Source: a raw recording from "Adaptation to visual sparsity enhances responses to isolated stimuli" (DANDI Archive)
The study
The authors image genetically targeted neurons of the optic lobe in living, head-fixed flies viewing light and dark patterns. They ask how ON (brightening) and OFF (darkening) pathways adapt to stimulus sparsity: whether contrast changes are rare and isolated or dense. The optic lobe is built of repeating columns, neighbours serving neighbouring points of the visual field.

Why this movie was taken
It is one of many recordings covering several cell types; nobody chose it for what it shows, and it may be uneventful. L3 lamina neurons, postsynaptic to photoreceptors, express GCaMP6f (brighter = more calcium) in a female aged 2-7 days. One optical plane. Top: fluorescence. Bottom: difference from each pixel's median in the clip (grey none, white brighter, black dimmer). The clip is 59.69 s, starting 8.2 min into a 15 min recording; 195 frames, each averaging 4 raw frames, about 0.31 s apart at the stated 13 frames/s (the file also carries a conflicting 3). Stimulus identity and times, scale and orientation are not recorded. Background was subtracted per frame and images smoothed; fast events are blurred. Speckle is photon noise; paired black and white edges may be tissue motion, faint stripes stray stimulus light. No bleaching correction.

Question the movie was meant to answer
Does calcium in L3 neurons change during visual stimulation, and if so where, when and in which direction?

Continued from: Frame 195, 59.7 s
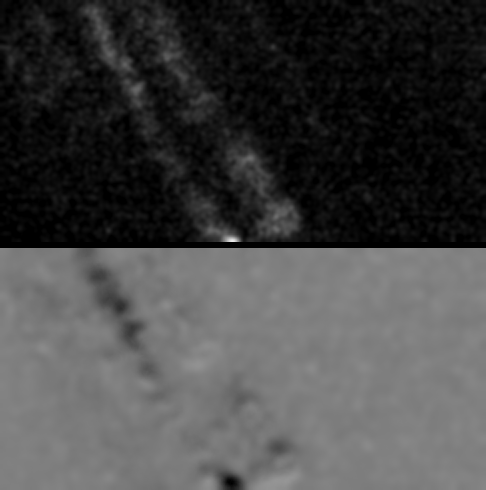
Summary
L3 neurons carry luminance and OFF signals from photoreceptors to medulla layer M3. From other work, light-driven histamine hyperpolarizes L3; darkening lifts that inhibition, and calcium enters its terminals. Here a row of probable L3 terminals repeatedly gained and lost calcium in unison within 0.3 s. Until 27 s the brightest stretch was busy: GCaMP6f averaged about 1.5 times its clip median, with bursts near 1.2, 2.8 to 4.3, 8.3, 9.8, 11.1, 13.8, 15.4, 17.2 to 18.2, 24.0, 24.9 (the largest, 2.6 times) and 26.2 s. At 27 s it fell to a lower regime, averaging about 0.7 until 33 s. Later there was one strong surge at 34.2 s and smaller rises near 29.8, 39.1, 41.8, 47.4, 49.5 and 58 s, with the deepest low at 54.5 s. Terminals farther along followed the same time course at roughly two thirds of the fractional size. The parallel band varied less but dimmed by up to a third in the deepest lows, when the tissue was also displaced.

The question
Partly. Calcium in L3 terminals changes clearly, in both directions, along the row; the bright stretch dominates partly because it has more fluorescence. The rises from 8.0 to 8.3, 24.6 to 24.9 and 33.8 to 34.2 s are among the best evidence, because the parallel band barely changes. Lows at 37.8, 51.1 and 57.5 s are convincing because displacement is small and the parallel band stays near its usual level. Whether vision causes these changes is unanswered: stimulus identity and times are missing, so rises cannot be matched to darkening or falls to light. The movie cannot test sparse against dense adaptation.

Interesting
1. The terminals switch at 27 s from frequent bursts to a low level with occasional rises: the stretch exceeds its median in 94% of frames before and 11% after. Displacement does not explain it, since frames with the row in the same position differ as much. A change of stimulus, perhaps from dense to sparse, would fit; an L3 recording from another fly also goes from repeated oscillation to isolated rises. I am confident of the switch, unsure of the cause. Aligning the trace to the stimulus log would test it.

2. Bright and dim terminals share one time course (correlation above 0.9). This suggests a common drive, such as a wide or full-field luminance change, with expression and focus setting amplitude, though shared motion adds to it. The balance along the stretch reverses later, perhaps from drift. Receptive-field mapping with a z-stack and a calcium-insensitive red marker would separate these.

3. Many late lows coincide with sideways tissue displacement (31.4, 37.2, 45.8, 54.5 s), and the short rises at 41.8 and 47.4 s with its return. Step-to-step changes are also less smooth than in two other L3 recordings. This may be only optical, but movement or arousal could also alter L3 signalling; I hold that weakly, since lows also occur with little displacement. Tracking leg movements while imaging both GCaMP6f and a red marker, in darkness and under constant light, would distinguish them.

